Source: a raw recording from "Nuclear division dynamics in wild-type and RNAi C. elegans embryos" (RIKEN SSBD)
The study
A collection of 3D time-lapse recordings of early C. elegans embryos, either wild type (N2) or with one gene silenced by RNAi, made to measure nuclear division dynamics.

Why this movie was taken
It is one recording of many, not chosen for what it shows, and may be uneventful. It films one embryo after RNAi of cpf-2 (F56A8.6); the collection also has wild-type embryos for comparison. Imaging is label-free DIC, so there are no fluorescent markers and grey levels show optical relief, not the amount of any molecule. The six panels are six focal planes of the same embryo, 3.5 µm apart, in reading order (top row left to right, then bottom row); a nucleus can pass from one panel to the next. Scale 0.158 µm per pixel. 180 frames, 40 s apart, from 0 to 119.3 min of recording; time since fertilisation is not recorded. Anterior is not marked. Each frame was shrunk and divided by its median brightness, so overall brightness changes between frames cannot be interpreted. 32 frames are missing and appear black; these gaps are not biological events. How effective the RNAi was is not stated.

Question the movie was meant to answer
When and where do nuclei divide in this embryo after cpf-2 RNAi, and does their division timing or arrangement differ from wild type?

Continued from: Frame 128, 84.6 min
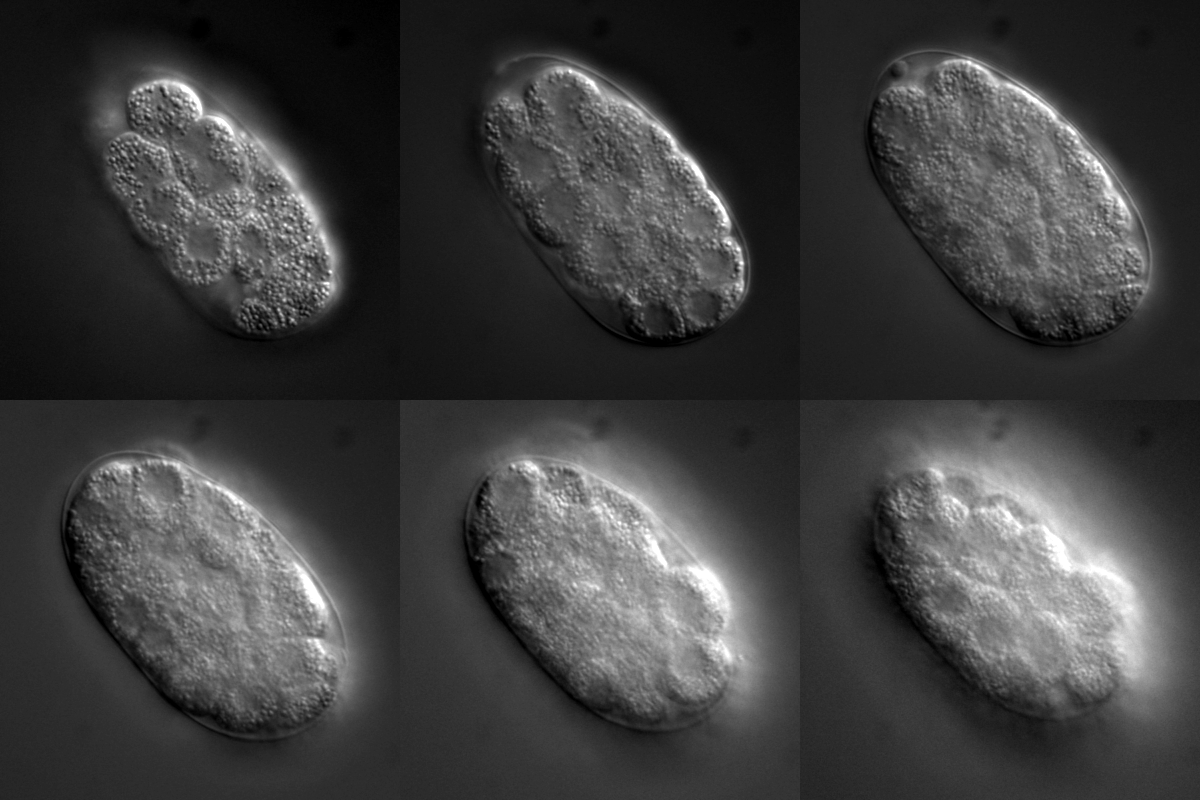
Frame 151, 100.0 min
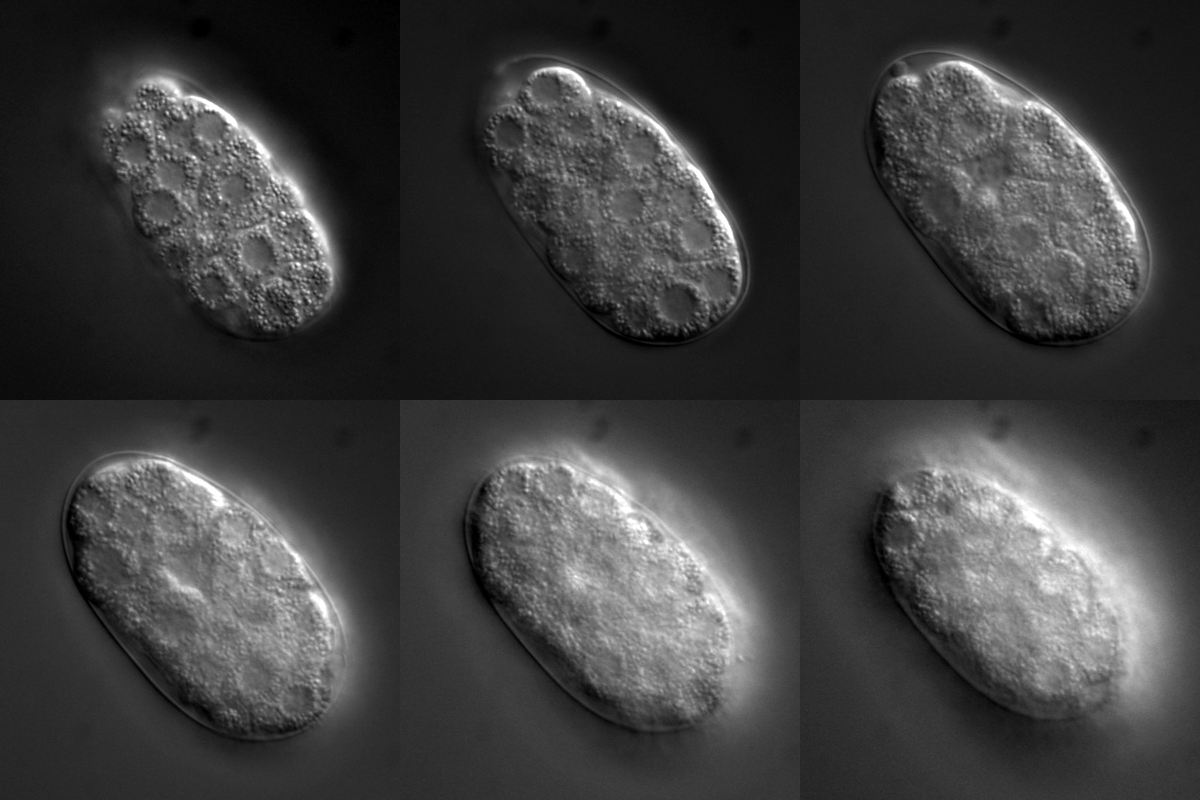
The AB lineage has completed the mitosis under way at 84.6 min, and its daughters have since stayed in interphase. The broad, ragged clearings gave way to smaller cells with compact nuclei by about 87–90 min. Those nuclei then grew into smooth, rimmed discs that persist at 100.0 min, while the deep clefts between cells flattened as mitotic rounding relaxed and contacts broadened. If every AB cell divided, there are now roughly 45 cells, though I cannot count them. About 15 min without another AB breakdown fits the lengthening wild-type cycles, so there is still no clear cpf-2 delay.

At the posterior, a large nucleus grew after 90 min in a cell beside the granular tip cell. I cannot confirm whether presumed P4 has divided.

An irregular gap has become conspicuous among the interior cells by 100.0 min, in the third and fourth planes. It is probably intercellular fluid, perhaps the small blastocoel. Wild-type E daughters ingress into this space through apical actomyosin constriction, but I cannot see ingression here.

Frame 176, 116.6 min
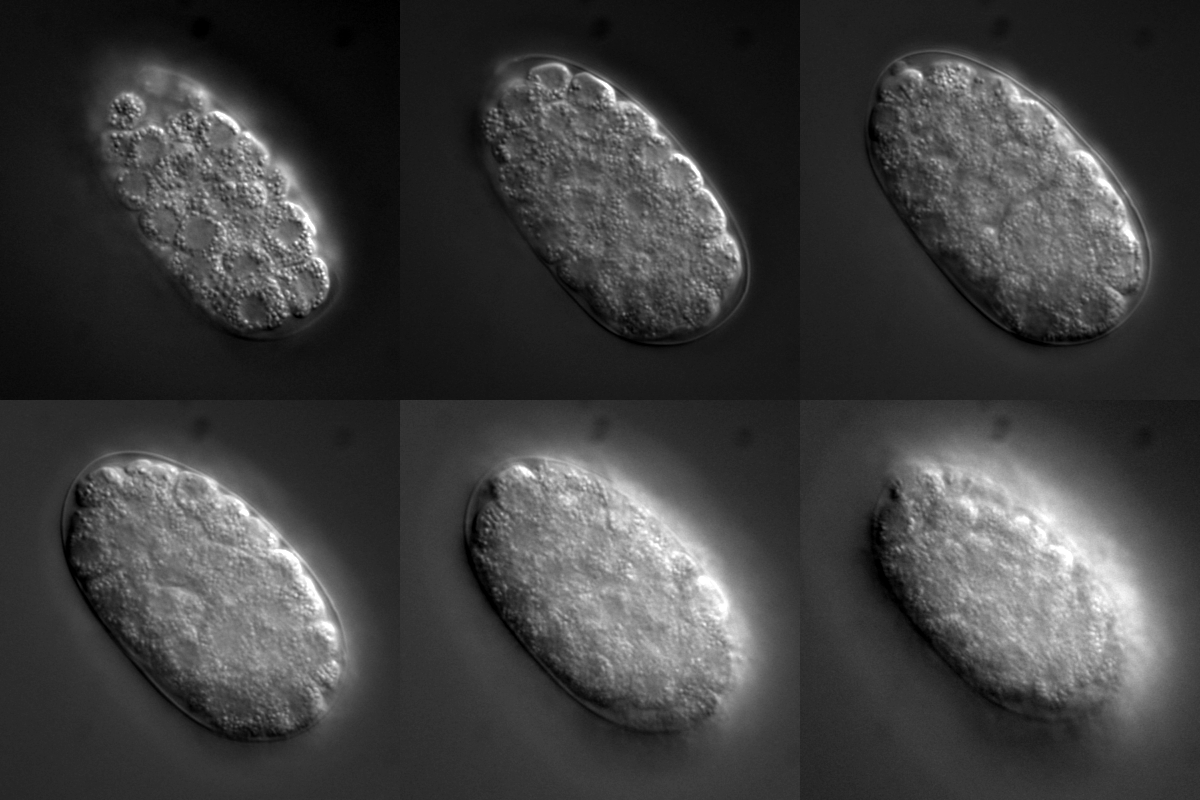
The AB lineage has gone through another, less tightly synchronous mitosis, and a posterior cell, probably D, divided just before it. Superficial AB nuclei stay smooth at 105.3 min, and most are still rimmed when cells on one flank bulge apart at 108.0–110.0 min. Anterior nuclei stretch into clear bands by 112.0–112.7 min, and by 114.0–116.6 min smaller cells with compact nuclei replace them. Breakdown therefore came at about 110.5–112 min, a cycle of roughly 26–29 min, up from 20–22. If every AB cell divided, there are now about 85–90 cells. Such slowing is expected in wild type, so there is still no clear cpf-2 delay.

The large nucleus beside the granular tip cell, round until 106.0 min, was ragged by 107.3 min and had been replaced by two smaller nuclei two planes apart by 108.0 min. If this cell is D, it cycled for about 42 min. One of the two nucleated cells at the posterior tip is a daughter of this division, not of P4.

Another posterior cell, perhaps a C descendant, lags: its large nucleus stays rimmed until about 114 min, then looks smaller and ragged by 116.6 min, probably entering mitosis.

The interior gap has shrunk, and smaller cells surround a rounded granular mass posteriorly. That fits internalised endoderm, although I did not see cells ingress. Two large interior nuclei kept their outlines until 114.7 min but are no longer distinct at 116.6 min.

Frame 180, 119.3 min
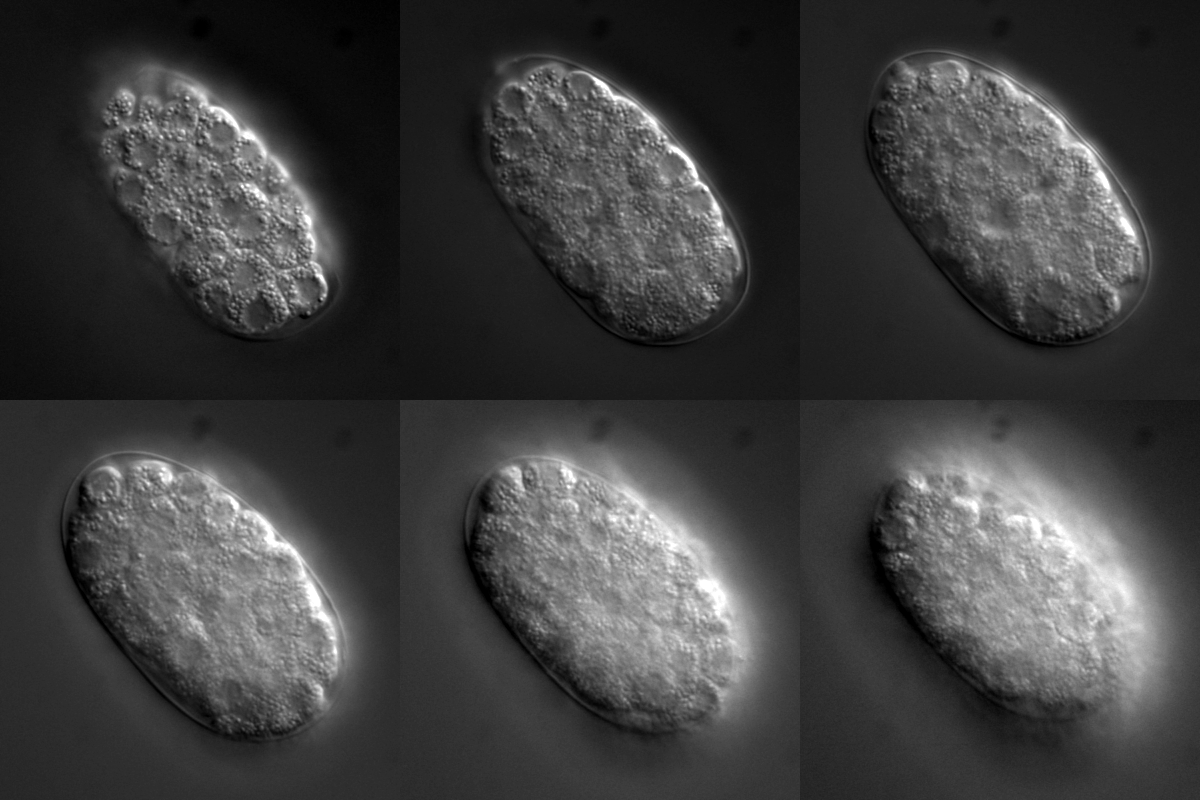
The last AB-lineage division is winding down. Small anterior cells now carry compact round nuclei in the second to fourth planes, and clefts in the fifth plane outline separate small cells, as expected when envelopes re-form after cytokinesis. An anterior cell that stood out as a round granular ball in the top plane had lost that profile by 118.0 min; it may have divided or sunk from focus.

The lagging posterior cell has probably divided too. In place of its ragged nucleus, two small clearings lie side by side from 117.3–118.0 min, though a neighbour could have risen into view. The tip cell that came from the division at about 107–108 min keeps its nucleus, as does its neighbour, whose origin remains open.

Inside the embryo in the third plane, the outline of the presumed endoderm has faded, and from 117.3 min two pairs of smaller clearings lie around the places where the two large interior nuclei had been. Those interior cells have probably divided; they could be the E daughters, but nothing here identifies them.

The recording ends with cleavage still proceeding. Division order and lengthening cycles resemble wild type, but this movie alone cannot exclude a small cpf-2 timing effect or weak RNAi.

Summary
The early C. elegans embryo cleaves rapidly on largely maternal supplies, combining unequal divisions with lineage-specific cycle lengths. The zygote lost its nuclear envelope at about 1.3–2 min and divided unequally by 7.3 min into presumed AB and P1. AB led, furrowing at 18.0 min, and P1 cleaved unequally at about 20–21 min, giving a rhomboid four-cell embryo in interphase by 26.0 min. ABa and ABp divided by 34.0 min, EMS at about 36 min and P2 by 40.0 min, completing eight cells. The AB lineage then divided again at about 46–48 min and entered further mitoses at about 62, 84 and 111 min. Presumed E and MS (about 53–54 min) and C (about 58–61 min) divided between the first two of these four rounds; presumed P3 divided with the second, by 65.3 min, into a tiny P4 and larger D. A posterior cell, probably D, divided at 107–108 min. Nuclear envelopes repeatedly broke down and re-formed as smooth discs, and cells rounded and then flattened against neighbours. By 119.3 min many small nucleated cells surrounded a granular interior, with cleavage still proceeding.

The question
The movie answers this for the early divisions and the AB rounds. Until 40.0 min, division times, order and axes are fairly clear: unequal zygote division (about 4–7.3 min), AB before P1 (18.0–21.3 min), then AB daughters, EMS and P2 (32.0–40.0 min). The frames at 26.0 and 40.0 min show the resulting arrangements. Cycles of roughly 14, 14–15, 13–14, 17–18, 20–22 and 26–29 min show progressive slowing. Four wild-type recordings of the same collection give similar intervals: 13–14 min from AB's division to that of its daughters, against 14–15 here and in a second cpf-2 embryo; about 32–33 min from there to the 8-to-16 AB mitosis in all six embryos; then 23–25 min in wild type against about 21 in both cpf-2 embryos; and about 24–30 min for the last round, against 26–29 here. Differences of one to four minutes in opposite directions, with frames 40 s apart, broad late mitoses and temperature unstated, are not evidence of a delay. No obvious cpf-2 phenotype appears. Later identities and cell counts are uncertain, and without a measure of knockdown neither a small effect nor normal cpf-2 function can be excluded.

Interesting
1. Cells appear to roll together inside the eggshell, most clearly at 40.0–44.7 min, when nuclei rise on one side and sink on the other while the presumed polar body stays put. Compression or chiral cortical flow could drive this. In other work such counter-rotating flows appear in dividing AB-lineage cells but are small in P/EMS cells (PMC7394549); no AB cell was cleaving during the roll, which favours compression or cell crowding. I am moderately confident; tracking nuclei in uncompressed and compressed embryos, with labelled myosin, would separate these causes.

2. Furrows in the zygote, P1 and P2 began mainly from one side; P2's entered from its free posterior cortex. Neighbour contact may bias ring closure in P1 and P2, but the zygote has no neighbours, so intrinsic ring asymmetry, which in wild-type zygotes depends on anillin (PMC12013513), probably contributes. Confidence is good for the zygote, moderate for the others. Imaging myosin and anillin in intact embryos and isolated blastomeres would test this.

3. An interior gap seen at 100.0 min had shrunk by 116.6 min around a granular mass, and two large interior nuclei there were replaced by two pairs of smaller clearings from 117.3 min. This could be a blastocoel being filled as endoderm precursors internalise and then divide. Confidence is low because ingression was not visible; membrane and endoderm reporters would show whether E descendants enter it.

